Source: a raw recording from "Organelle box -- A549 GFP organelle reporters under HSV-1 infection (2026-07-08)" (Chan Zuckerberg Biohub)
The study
Live A549 human lung adenocarcinoma cells, each well carrying one GFP-tagged organelle marker, were left uninfected or given mCherry-tagged herpes simplex virus 1 (HSV-1) at MOI 3, and imaged on a spinning-disk confocal.

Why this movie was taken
It is one field of many in a collection pairing organelle reporters with label-free imaging, with and without virus. For this marker there are 32 infected fields (wells B1, C1) and 18 uninfected fields (A1, D1); nobody chose this field for what it shows. Top left: GFP-SEC61B, an endoplasmic reticulum marker (maximum projection, possibly not the cells' whole depth). Top right: label-free phase, reconstructed from brightfield, one plane. Bottom left: the virus's mCherry, which fills infected cells, one plane. Bottom right: Hoechst (DNA), one plane. Seven frames, at 0, 3, 6, 9, 12, 15 and 18 h after virus was added; 0.351 µm per pixel. Contrast is fixed, with gamma 0.7; the brightest parts can saturate. There is no correction for bleaching, drift or focus. Cells can move, divide or detach unseen between frames.

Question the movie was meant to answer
Do the ER reporter, cell shape, nuclear DNA stain and viral mCherry signal change over 18 h after virus addition, and if so when and in which cells?

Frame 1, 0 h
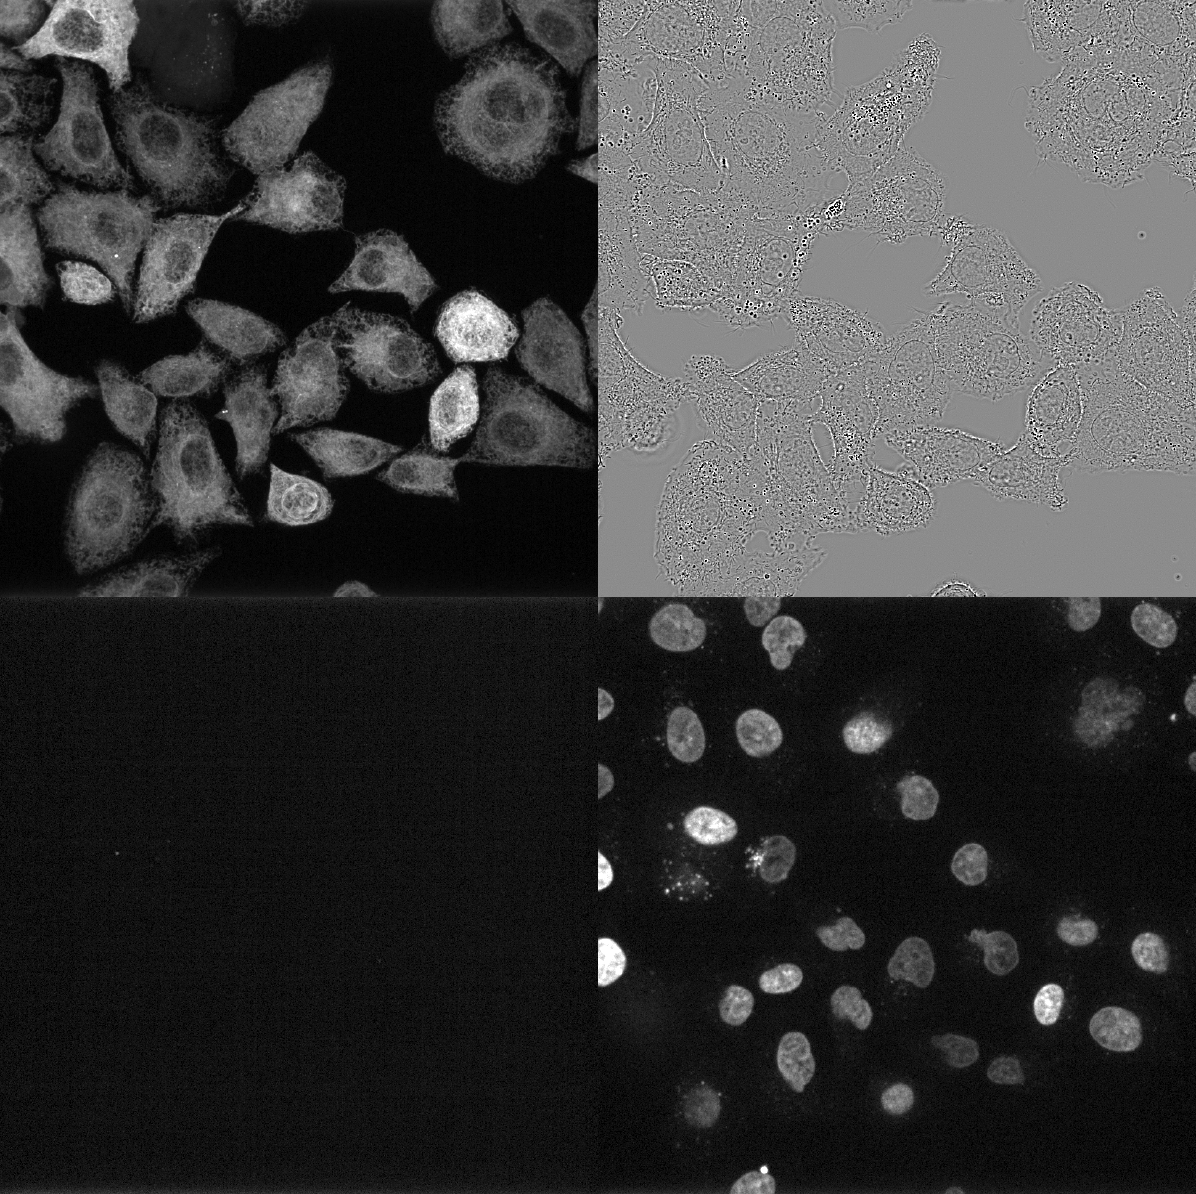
The system is a patchy layer of A549 lung epithelial cells whose ER carries GFP-SEC61B, a subunit of the channel through which new secretory and membrane proteins enter the ER. The ER is continuous with the nuclear envelope, and here it forms a dense mass around each nucleus, thinning to an open network at the spread edges, with a nuclear rim in many cells. Reporter level differs widely: a few compact cells are very bright, and one near the top is almost unlabelled, so each cell is best compared with itself.

HSV-1 is known to deliver its DNA through nuclear pores, replicate and assemble capsids in the nucleus, and make its glycoproteins at the ER. The experiment therefore asks whether viral gene expression, reported by mCherry, is accompanied by changes in ER, chromatin and cell shape. At MOI 3, about 95% of cells should receive infectious virus if it is spread randomly, but timing can vary.

At 0 h no cell shows mCherry filling, as expected before viral protein accumulates. Most cells are flat and attached, with intact interphase nuclei. Some nuclei are already lobed, notably one large, dim one, and several cells have Hoechst-positive specks outside the nucleus, perhaps dye in lysosomes or DNA fragments. These features precede detectable infection.

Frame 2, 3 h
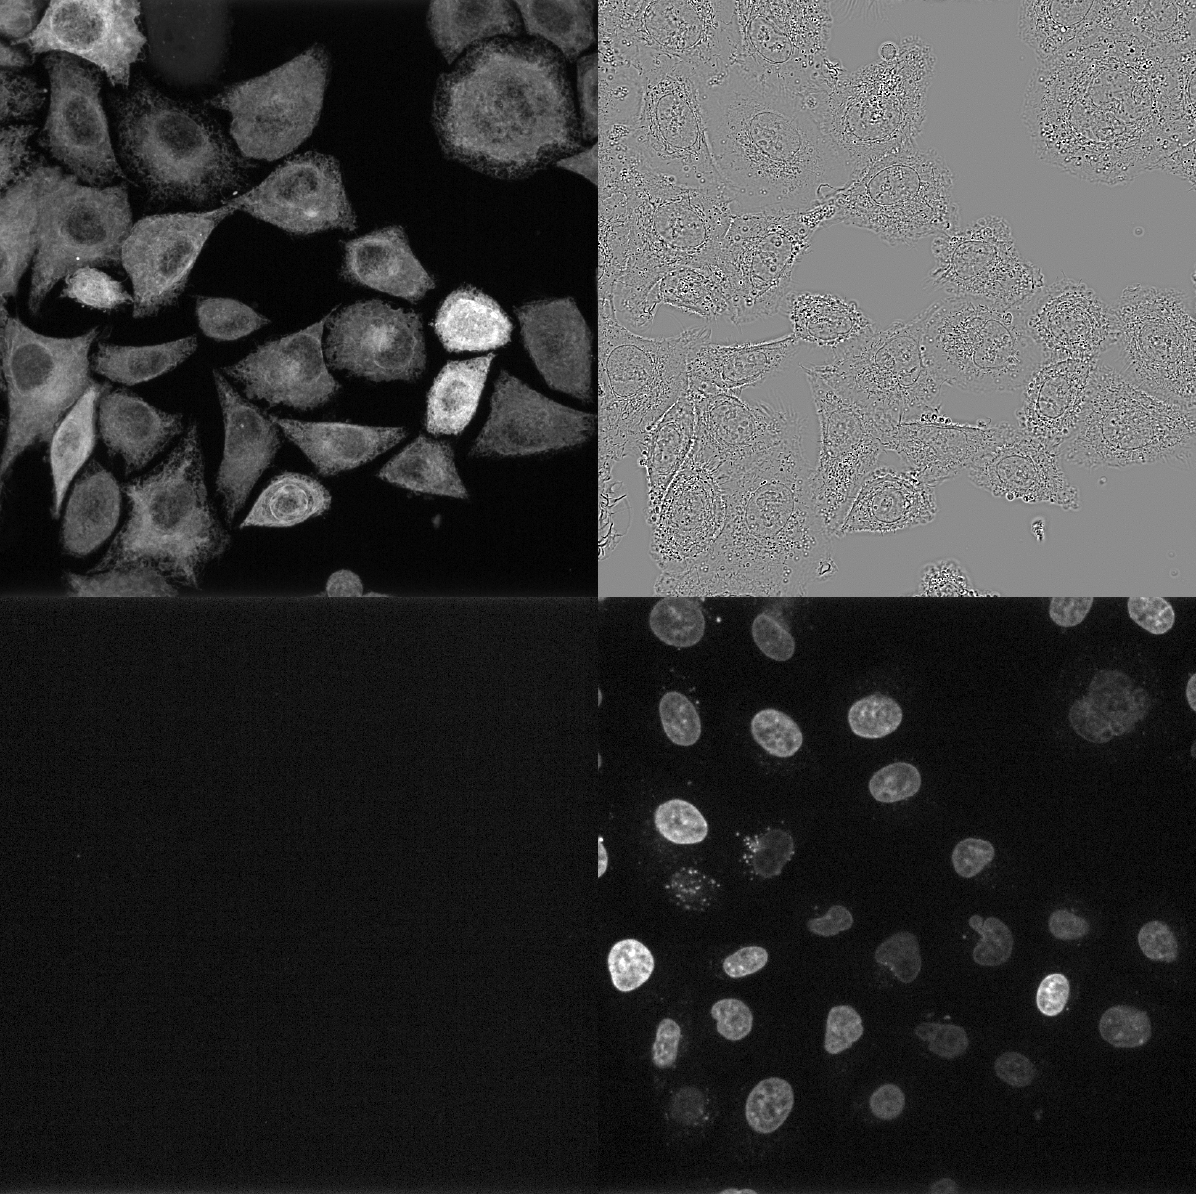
The cells remain in a phase before detectable viral protein: none fills with mCherry by 3 h. This does not mean they are uninfected. In other HSV-1 infections, genomes reach the nucleus and the first viral genes are transcribed within this time, but enough mCherry must be made and mature before it shows.

Meanwhile the cells crawl and reshape, probably by ordinary actin-driven motility. A spindle-shaped cell now lies among those at the lower left, the small cell in the centre has drawn in to a compact form, and its larger neighbour has lost much of its lacy ER fringe and become rounder. The ER follows these shapes, keeping a perinuclear mass, fine peripheral network and nuclear rims. A few cells show a denser ER patch beside the nucleus, though some had one at 0 h. Nuclei stay in interphase without clear chromatin rearrangement; their crisper Hoechst texture may partly be focus. Without mCherry, these changes cannot be assigned to virus.

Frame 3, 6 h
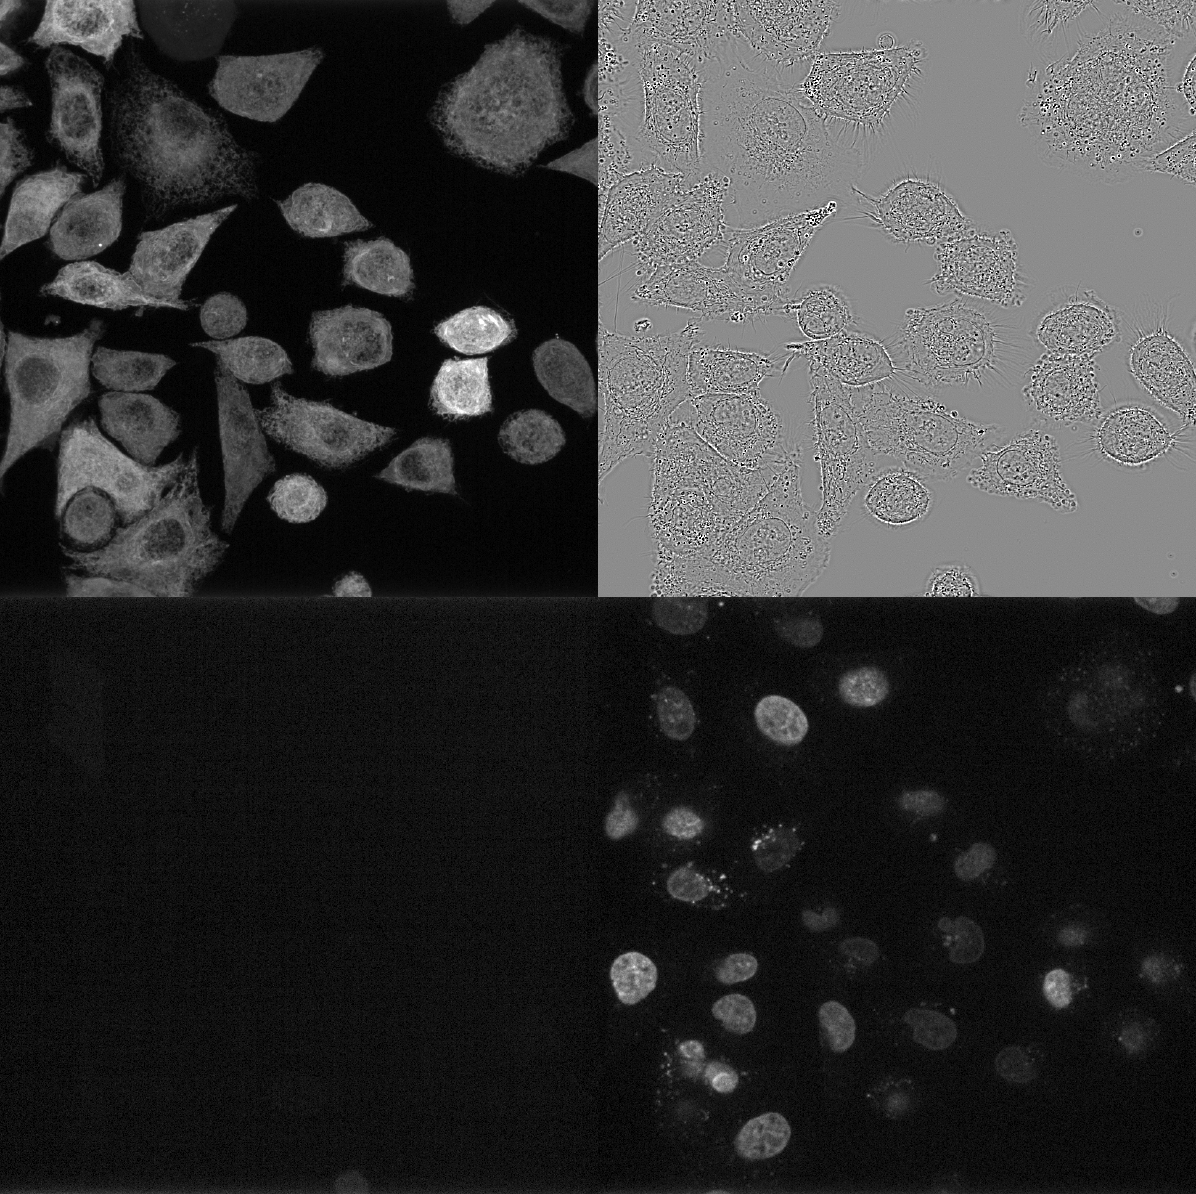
Many cells are now losing their spread adhesion. Several across the centre and right have drawn in to ovals or spheres, leaving thin retraction fibres that show where they were attached, and the area covered by labelled cells falls from about 54% to 44% of the field. In uninfected fields of the same experiment cells stay flat and cover more area over these hours, so the rounding belongs to the virus-treated wells. Infection is the likely cause, since HSV-1's early protein ICP4 is reported to activate the cytoskeletal regulator Rap1b (PMC10385634), although a toxic effect of the inoculum could do the same. Mitosis explains it poorly, since no rounded cell shows a clear metaphase plate.

The ER retracts with the cell body: lacy fringes shrink and the reporter packs around the nucleus, so brighter ER may mean thicker cells rather than more SEC61B. Nuclei blur or dim in many rounded cells, probably because they rise out of the Hoechst plane.

mCherry is just detectable in two cells, a rounded one at the lower edge and an elongated, attached one at upper left, and marginal in one or two spheres. Rounding therefore does not track detectable mCherry, and some cells, including a large one with lacy ER, remain spread. A spread cell at lower left, probably the former spindle, holds two compact Hoechst-bright bodies, perhaps daughter nuclei or one nucleus in pieces.

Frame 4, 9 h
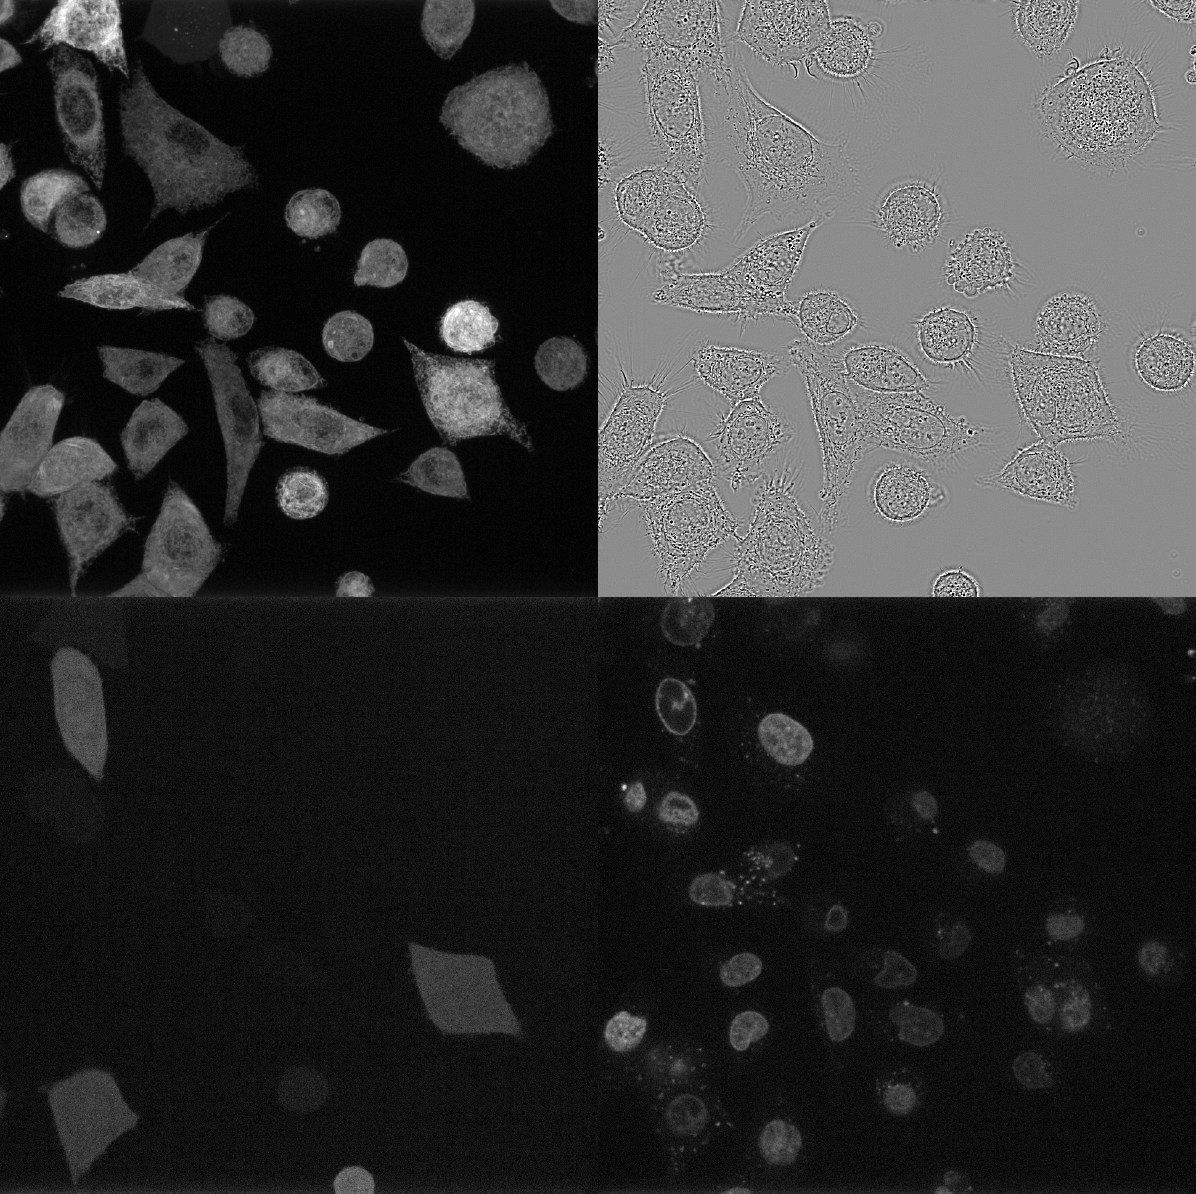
Viral gene expression is now well under way in a minority of cells. The elongated upper-left cell and the rounded one at the lower edge, both barely positive at 6 h, have accumulated much more mCherry. An angular lower-left cell and the strongly labelled diamond-shaped cell on the right have also become positive, and several others are faint, including the left-hand pair and a bright sphere at lower right.

The diamond cell is probably the first fusion. At 6 h a compact, very bright cell lay beside a dim sphere, each with one nucleus. Now the sphere is gone, and the larger diamond contains two nuclei and about as much total SEC61B as both neighbours together, spread through a dimmer ER. HSV-1 glycoproteins can fuse neighbouring membranes, although detachment of the sphere or overlap remains possible.

In the elongated cell, Hoechst-stained chromatin has moved to the nuclear rim, leaving a dim interior with a small central remnant. Expanding viral replication compartments displace host chromatin outward in this way (PMC6832731), so they are the likely cause. A few other nuclei are partly rimmed.

Rounding has spread, and the large upper-right cell has contracted. Yet most spheres lack clear mCherry, while three of the four clearest positives are attached, so rounding does not simply follow mCherry. SEC61B still outlines the nucleus in the elongated cell, without obvious ER breakdown.

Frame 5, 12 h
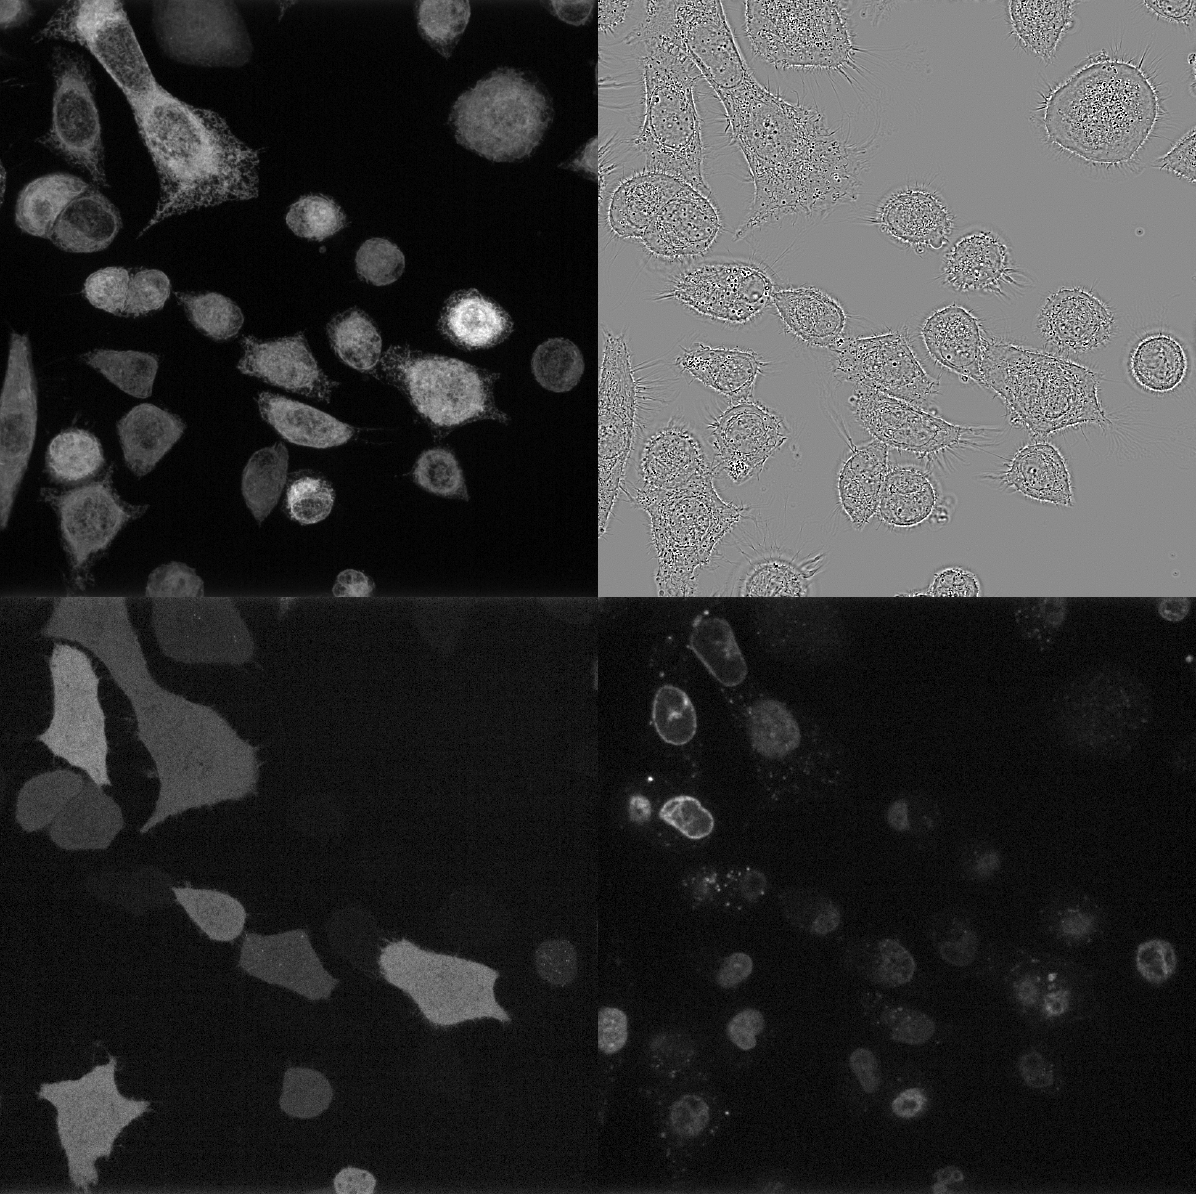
Viral gene expression is spreading through the population while the early positives keep accumulating mCherry. The left-hand pair, a small central cell and its lacy-edged neighbour, all faint at 9 h, are now clearly positive. The almost reporter-free cell at the top and a sphere at the right are newly positive, and both already carry tiny mCherry specks.

The bright upper-left cell and the large spread cell below it have probably fused, like the two cells that seem to have made the diamond cell. At 9 h they differed in SEC61B, and only the upper one had faint mCherry. Now the mCherry is nearly even across both, no clear boundary separates them, and the lower cell's ER has brightened sharply into a lacy network. Membrane fusion by viral glycoproteins would let cytoplasm and ER mix in this way, although overlap with separate expression remains possible.

Chromatin has moved to the rim in this upper nucleus, in one of the left pair and in the sphere at the right, consistent with growing replication compartments. Most strong positives remain spread with reticular ER, while some cells without clear mCherry, including two at lower left, have newly rounded or contracted, so rounding still does not mark expression.

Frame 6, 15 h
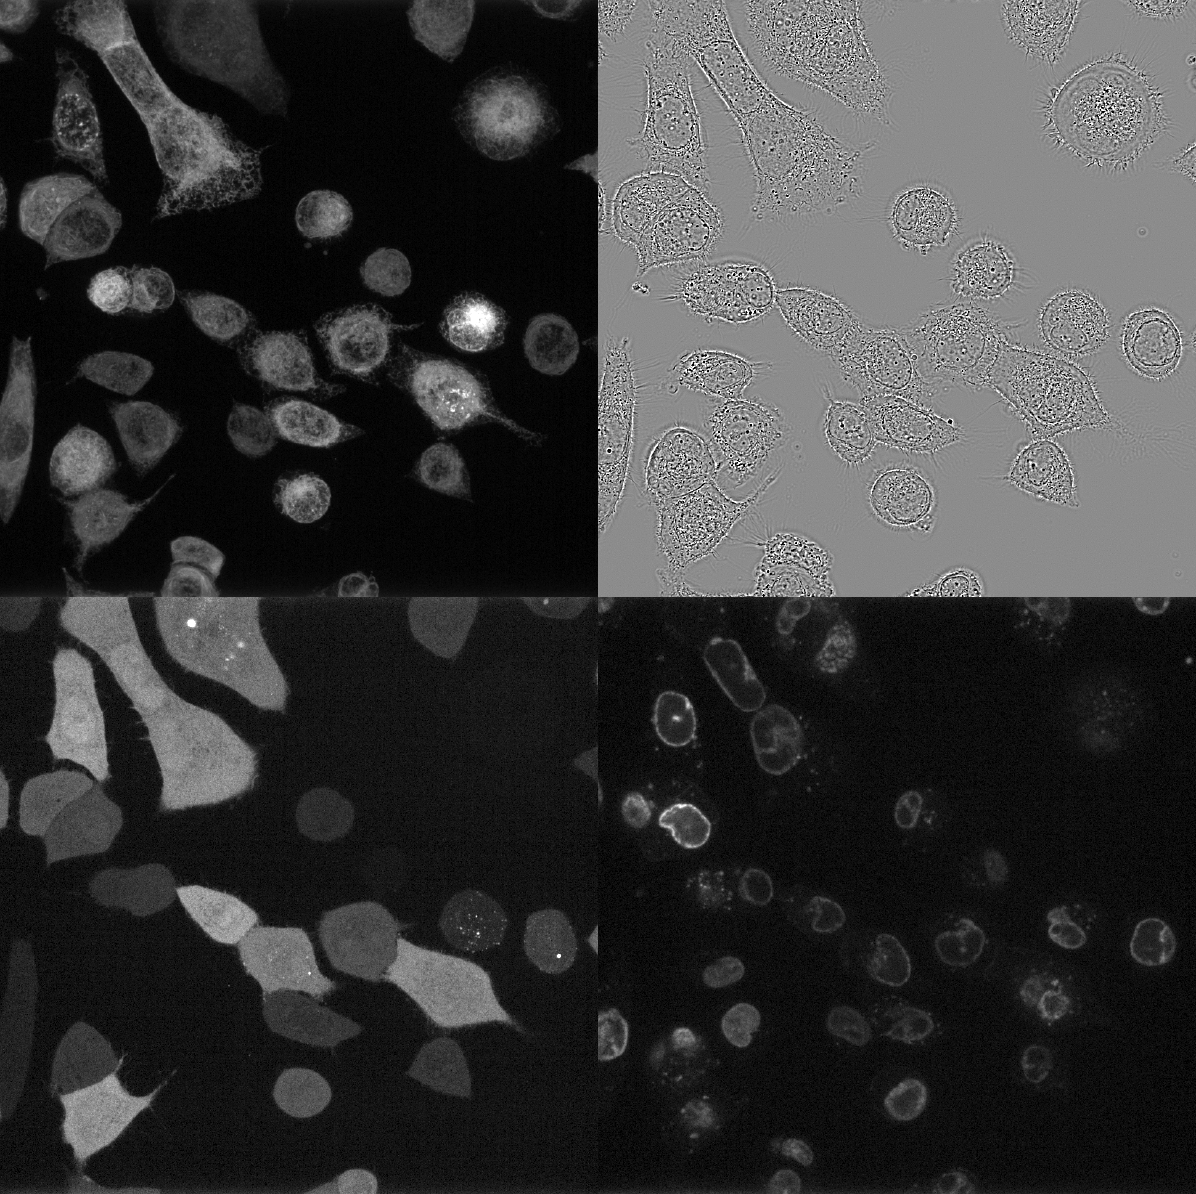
Viral gene expression now reaches most of the layer, and the nuclear changes follow it. Several spheres that rounded without clear mCherry have turned positive, so their rounding preceded detectable expression. The large upper-right cell and two compact lower-left cells remain negative, and the latter keep evenly filled nuclei.

Chromatin now rims both nuclei of the probable fused cell and many nuclei along the central chain, consistent with enlarging replication compartments. The fused cell has brightened throughout without an mCherry step between its halves, supporting shared cytoplasm. Fusion is not general, since the left-hand pair and the chain keep sharp mCherry steps at their contacts.

In strong, early positives, the ER itself is changing: SEC61B forms bright spots around or over the nucleus of the elongated cell and over only one of the diamond cell's two nuclei. These could be stacked or folded ER and nuclear membrane, or reporter aggregates. The mCherry specks in the nearly reporter-free cell have become large globules, and spots have formed in the very bright sphere and grown in the sphere beside it; they may be viral assemblies, aggregates or lysosomes. One central positive has respread, so rounding is partly reversible.

